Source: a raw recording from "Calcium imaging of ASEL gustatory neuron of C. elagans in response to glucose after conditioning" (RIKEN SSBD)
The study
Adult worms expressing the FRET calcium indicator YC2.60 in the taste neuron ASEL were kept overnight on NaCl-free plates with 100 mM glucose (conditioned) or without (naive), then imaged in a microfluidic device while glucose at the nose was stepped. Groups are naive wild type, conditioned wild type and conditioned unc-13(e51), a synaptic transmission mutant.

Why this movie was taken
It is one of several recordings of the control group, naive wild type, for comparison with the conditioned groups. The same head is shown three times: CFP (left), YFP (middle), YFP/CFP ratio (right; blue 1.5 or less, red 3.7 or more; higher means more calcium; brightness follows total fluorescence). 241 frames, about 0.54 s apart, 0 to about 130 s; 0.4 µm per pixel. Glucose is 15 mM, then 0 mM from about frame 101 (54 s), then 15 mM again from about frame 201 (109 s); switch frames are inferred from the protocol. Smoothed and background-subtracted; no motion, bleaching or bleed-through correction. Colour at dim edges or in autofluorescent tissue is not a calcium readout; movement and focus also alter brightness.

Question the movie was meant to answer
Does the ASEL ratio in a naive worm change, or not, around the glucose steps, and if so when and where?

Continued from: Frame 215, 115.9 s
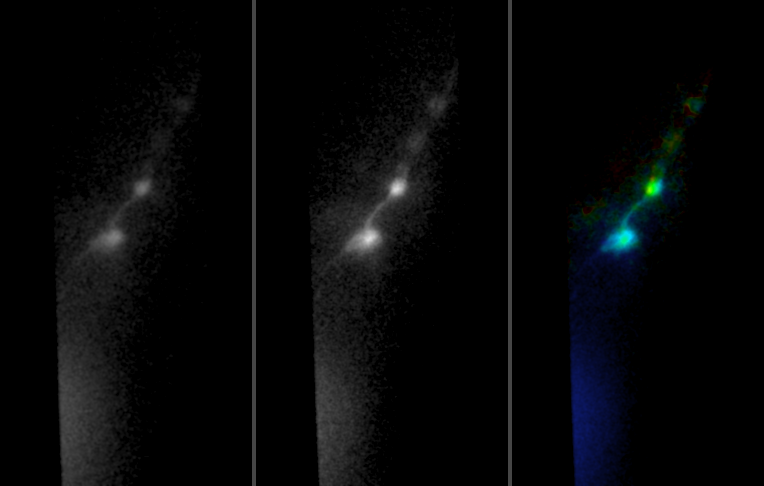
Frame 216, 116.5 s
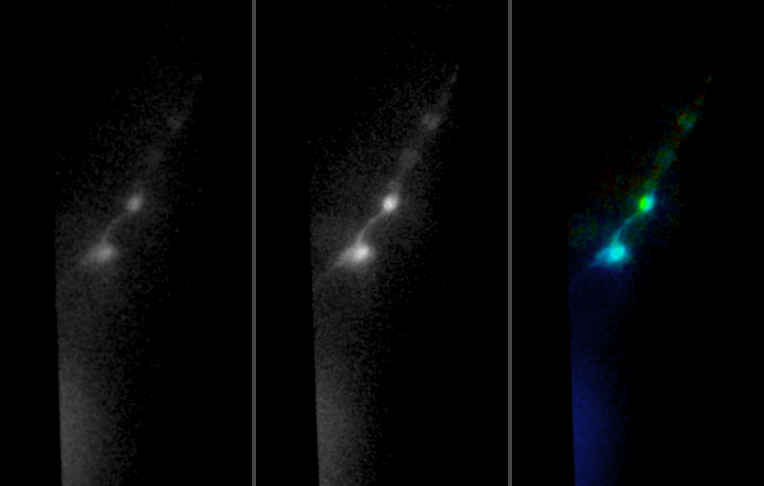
ASEL's calcium stays close to its pre-removal level over this half second, about 8 s after glucose is due to return. The soma ratio remains near 2.2. Its slightly higher core has evened out with the rest of the cell body, a change no larger than flicker but in line with the preceding decline. Pumps and exchangers probably still outpace a small residual entry, and restoration has still evoked no calcium jump. This half second adds nothing to the evidence that glucose quiets the cell, which rests on the timing of the fall.

The worm's head slips backward by nearly 7 µm, about one soma width, carrying soma, bright spot and probable dendrite together, so this continues the retreat that began just before and is probably muscle-driven. The soma's ratio barely responds to this quick shift, which again supports its reliability. The spot keeps its side-to-side gradient, with its higher flank easing from about 2.7 to 2.6 and the other near 2.3, so its average stays somewhat above the soma's and is still coming down.

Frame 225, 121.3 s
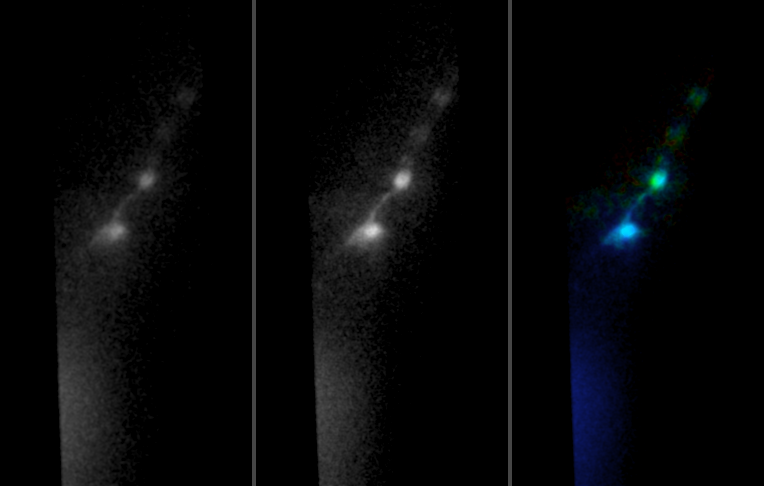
ASEL's calcium completes its return to the pre-removal range about 13 s after glucose is due back. The soma ratio eases from about 2.2 to roughly 2.0, mostly by 119.7 s, and then levels off. It does not undershoot the range seen before removal, so restored glucose has neither evoked a calcium jump nor pushed the cell below its earlier baseline.

Probably pumps and exchangers have cleared most of the remaining excess while voltage-gated entry stays low. CFP brightens by about a tenth while YFP holds or rises slightly, so YFP loss by bleaching is not what lowers the ratio. Glucose may have helped by removing the drive that had held ASEL above baseline without it, though this slowing tail by itself looks like simple clearance.

The head creeps noseward by about 10 µm, more than one soma width, reversing its recent retreat, and the soma's slow decline does not follow these reversals. The bright spot falls from about 2.5 to 2.2 to 2.4 with more flicker, its high-ratio flank shrinking after about 120 s. It appears to follow late, as it has before.

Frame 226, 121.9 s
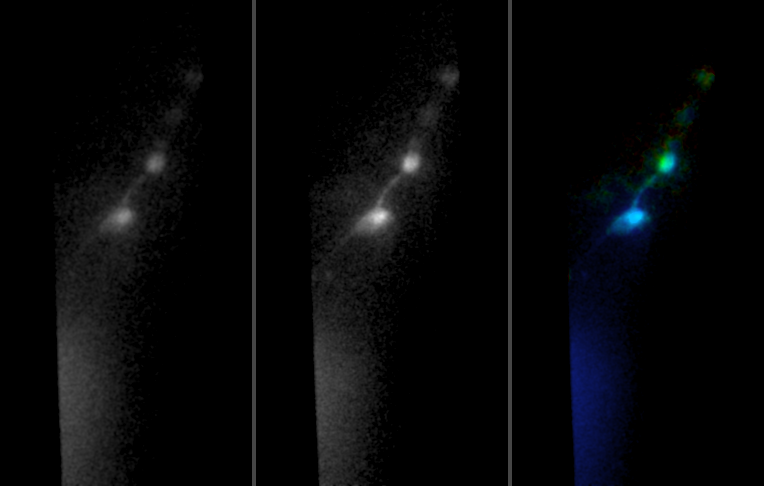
ASEL's calcium holds at its pre-removal level over this half second, about 13 s after glucose is due to return. The soma ratio stays near 2.0, with any slight dip in its core no larger than flicker, so restoration has still evoked neither a rise nor an undershoot. Voltage-gated entry is probably low and balanced by pumps and exchangers, leaving the cell near rest in this naive worm.

The worm's head advances again, continuing its recent creep noseward. The soma moves about 6 µm, roughly one soma width, and the bright spot about 1 µm more, so the process between them lengthens, probably as head muscles change posture. The soma looks more elongated, which fits a small tilt or blur from this movement, yet its ratio barely changes. The bright spot's average stays near 2.3, slightly above the soma, so it gives no evidence of a new local calcium signal.

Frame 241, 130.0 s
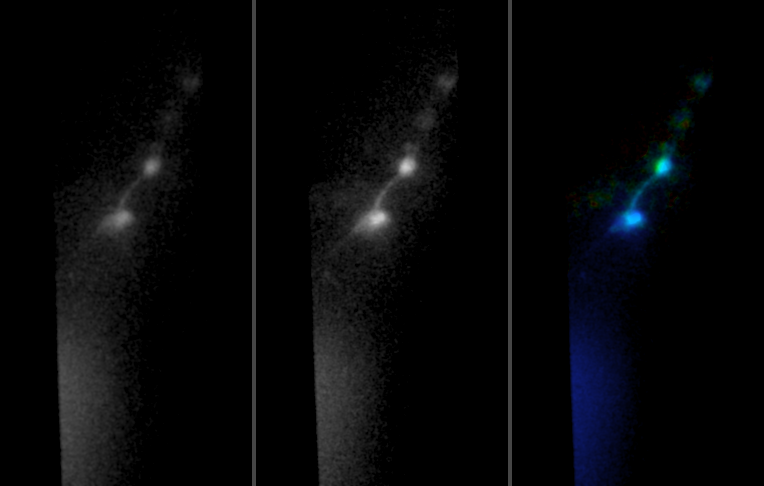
ASEL settles to the lower part of its pre-removal calcium range, about 21 s after glucose is due back. The soma ratio slips gradually from about 2.0 to roughly 1.9, with no transient and no clear undershoot. The bright spot falls too, its high-ratio flank shrinking as it nears 2.1 to 2.2. The head creeps slightly noseward until about 124.6 s and then backward, and the spot's gradient has often changed with movement, so the soma remains the better readout.

Pumps and exchangers have probably cleared nearly all the excess, with little voltage-gated entry remaining. CFP and YFP are now both about a tenth below their levels just before removal, so bleaching or focus has cost both channels alike, and unequal bleaching can have shifted the ratio only slightly.

In this naive worm, ASEL therefore responded across soma, process and bright spot within a second of the inferred glucose removal, recovered slowly with a second, unprompted rise, and began falling back to baseline within a second of the inferred restoration, with no excitatory response to it. The timing suggests that restored glucose quiets the cell. Whether glucose acts on ASEL directly is open, and one worm cannot settle either point.

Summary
ASEL is a taste neuron whose dendrite samples the fluid at the nose. YC2.60 reports its calcium, which probably enters mainly through voltage-gated channels and is cleared by pumps and exchangers. In 15 mM glucose the soma ratio drifted from about 2.3 to 1.8 over the first 32 s, probably mostly through calcium clearance, then wandered between 1.75 and 1.95. As the head advanced at 51 to 52.5 s it crept up to 2.2. Between 54.2 and 54.7 s, at the first time point after the inferred glucose removal, calcium jumped in soma, process and bright spot. The soma reached the top of the scale (about 3.7) by 56 to 59 s, with YFP brightening as CFP dimmed. It fell to about 3.0 by 68 to 74 s and 2.5 by 83 s, so the response adapted but left a long tail. A second, slower rise from 2.6 at 89 s reached about 3.6 at 94 s without any programmed step, then fell to a shelf near 2.95 from 104.5 s. From that shelf the ratio dropped to 2.5 between 108.3 and 110.5 s, as glucose was due to return, and continued to about 2.2 by 116 s and 1.9 by 130 s. The bright spot lagged the soma during both the rise and the final fall.

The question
Yes, the naive ASEL ratio changes around both steps, strongly for removal and more tentatively for restoration. It rises from about 2.2 to 3.7 between frames 101 and 105 (54.2 to 56.3 s) and stays near its peak until about frame 111. The rise starts together in soma, process and bright spot, but the soma climbs about half a second ahead of the spot. Restoration evokes no rise in frames 201 to 241. Instead the soma falls from 2.97 to 2.50 between frames 201 and 205, starting at the first time point after the inferred switch. In this worm alone that could be decay of the second rise, since a similar drop occurred at about 104 s. However, three other naive worms and one conditioned worm of the set also rise within about a second of inferred removal and fall within about 1 to 2 s of inferred restoration, although they move their heads at different times. Switch times are inferred, display saturation hides the true peak, and this worm cannot show an effect of conditioning.

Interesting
1. ASEL is excited by removal of glucose and apparently quieted by its return, whereas in salt sensing it responds to up-steps. It may carry an "off" signal for glucose, directly or through other neurons. The timing is convincing; the cause is not, since flow or osmotic change comes with the same switch. Test with glucose-to-glucose flow switches, osmotically matched steps, and naive *unc-13* and *tax-4* mutants.

2. The second rise (about 89 to 94 s) has no matching step. It could reflect intrinsic excitability, network input or uncontrolled flow. I am fairly sure it is real, since CFP dims while most of the climb comes with the head nearly still, and two of the three other naive worms also show rises without a step. Test with longer glucose-free recordings, a flow tracer, and mutants lacking synaptic or dense-core-vesicle release.

3. The head advances about 8 µm just before removal and pulls back about 17 µm at 56 to 58 s, after calcium has risen. A link from ASEL to withdrawal is doubtful: in salt sensing, ASEL activation promotes forward runs (PMC6333676), similar movements occur elsewhere without a calcium change, and this one soon reverses. Test by relating calcium to head motion across many worms, then silencing or optogenetically activating ASEL.

